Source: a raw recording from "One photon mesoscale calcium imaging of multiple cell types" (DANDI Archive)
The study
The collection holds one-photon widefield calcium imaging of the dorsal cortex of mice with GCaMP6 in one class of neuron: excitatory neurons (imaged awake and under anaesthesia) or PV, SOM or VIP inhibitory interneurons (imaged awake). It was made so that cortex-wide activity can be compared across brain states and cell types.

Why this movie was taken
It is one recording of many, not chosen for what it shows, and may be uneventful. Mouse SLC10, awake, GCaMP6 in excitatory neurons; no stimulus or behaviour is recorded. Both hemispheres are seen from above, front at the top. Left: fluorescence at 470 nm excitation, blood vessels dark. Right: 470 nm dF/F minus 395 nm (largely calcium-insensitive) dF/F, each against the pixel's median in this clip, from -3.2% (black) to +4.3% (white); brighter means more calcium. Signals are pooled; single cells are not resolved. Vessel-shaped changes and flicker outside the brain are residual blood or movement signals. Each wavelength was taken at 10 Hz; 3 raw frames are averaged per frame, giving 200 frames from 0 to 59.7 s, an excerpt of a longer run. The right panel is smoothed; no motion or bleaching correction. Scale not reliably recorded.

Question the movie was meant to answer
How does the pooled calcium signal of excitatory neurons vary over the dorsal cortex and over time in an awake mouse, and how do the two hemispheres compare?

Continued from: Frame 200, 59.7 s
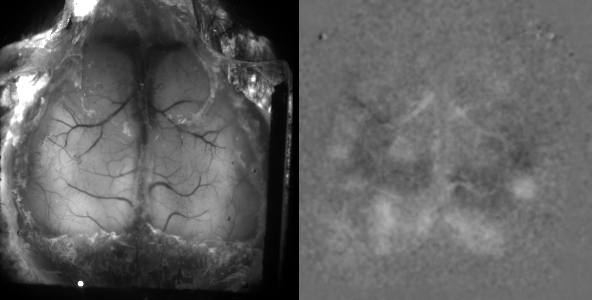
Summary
Excitatory neurons in dorsal cortex are linked by recurrent, callosal and thalamic connections. When they fire, calcium enters and GCaMP6 brightens, so each spot reports pooled local activity. In this awake mouse, activity never settled: it moved between a few largely bilateral layouts, often within 0.3–0.6 s. Posterior and medial cortex burst at 2.1 and 26.7 s and collapsed within 0.3 s, leaving visual remnants at 27.0 s. Anterolateral cortex, probably motor and anterior somatosensory, activated at 11.1, 15.9, 56.4 and, in pulses, 58.2–59.1 s. Lateral, probably barrel, and medial frontal cortex rose together at 16.8, 18.6, 22.2, 49.8 and 57.3 s, and more weakly at 33.0 s. Central, probably limb and trunk somatosensory, cortex dominated from 38.4 to 40.2 s, and retrosplenial strips were strong at 20.7, 51.6, 54.6, 56.7 and 57.6 s. Early lows, as at 3.9, 27.9 and 31.8 s, mixed reduced firing with blood absorption; after the movement seen near 39.9 s the blood reference was mostly raised, so absorption explains little of the later lows. Visual cortex was active on both sides at 59.4 s and the clip ended weak and patchy. Shared thalamic, arousal or movement-related input probably selected the layouts, but no behaviour was recorded.

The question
The movie answers this partly. Excitatory calcium varies by area and within fractions of a second, with sensorimotor, visual and retrosplenial regions rising together or in opposition; 15.9 s (anterolateral high, central band low) and 38.7 s (central high, visual not recruited) show this clearly. The hemispheres usually share a layout: the median left–right mirror correlation of a frame is about 0.8, and matched areas correlate over time at about 0.8–0.95, least for visual cortex. Strengths differ: the right anterolateral low is deeper at 27.0 s, and the right central peak stronger at 38.7 s. Side-specific visual events break the match, on the right at 29.4 s and on the left at 33.9 and 40.8 s, and the leading side changes. Area names are inferred from position. Residual blood and movement signals, one animal and one minute leave amplitudes, causes and generality unresolved.

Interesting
1. Deep lows followed the posterior bursts at 2.1, 26.7 and 30.0–30.6 s by about 1–2 s, and the blood reference fell by 2–4% with them. Absorption that was not fully removed therefore probably deepened them, as it does in uncorrected GCaMP recordings (PMC5003860). But some calcium lows outlast the reference fall or reverse before it, so adaptation, inhibition or lost drive probably also paused firing. The sequence is fairly certain, the split between causes is not. Electrode recordings with separate haemoglobin imaging would test it.

2. Barrel and medial frontal cortex co-activated at least five times, from 16.8 to 57.3 s. This could be a whisker sensorimotor circuit recruited as a unit. In whisking mice, barrel activity depends on thalamic and secondary somatosensory input more than on motor cortex (PMC10860602), so a shared input may be likelier than one area driving the other. The pairing is fairly certain, the whisker link a guess. Whisker video, then silencing either area or the thalamus, would test it.

3. Retrosplenial and anterolateral cortex were raised together at 56.4–56.7 s but opposed at 57.6 and 58.2 s, and over the minute they were almost uncorrelated (about 0.1). Their coupling may depend on brain state. Confidence is low, because examples are few and deviations are measured from each pixel's clip median. Longer recordings with pupil and movement tracking could test whether arousal or locomotion predicts the sign of their correlation.

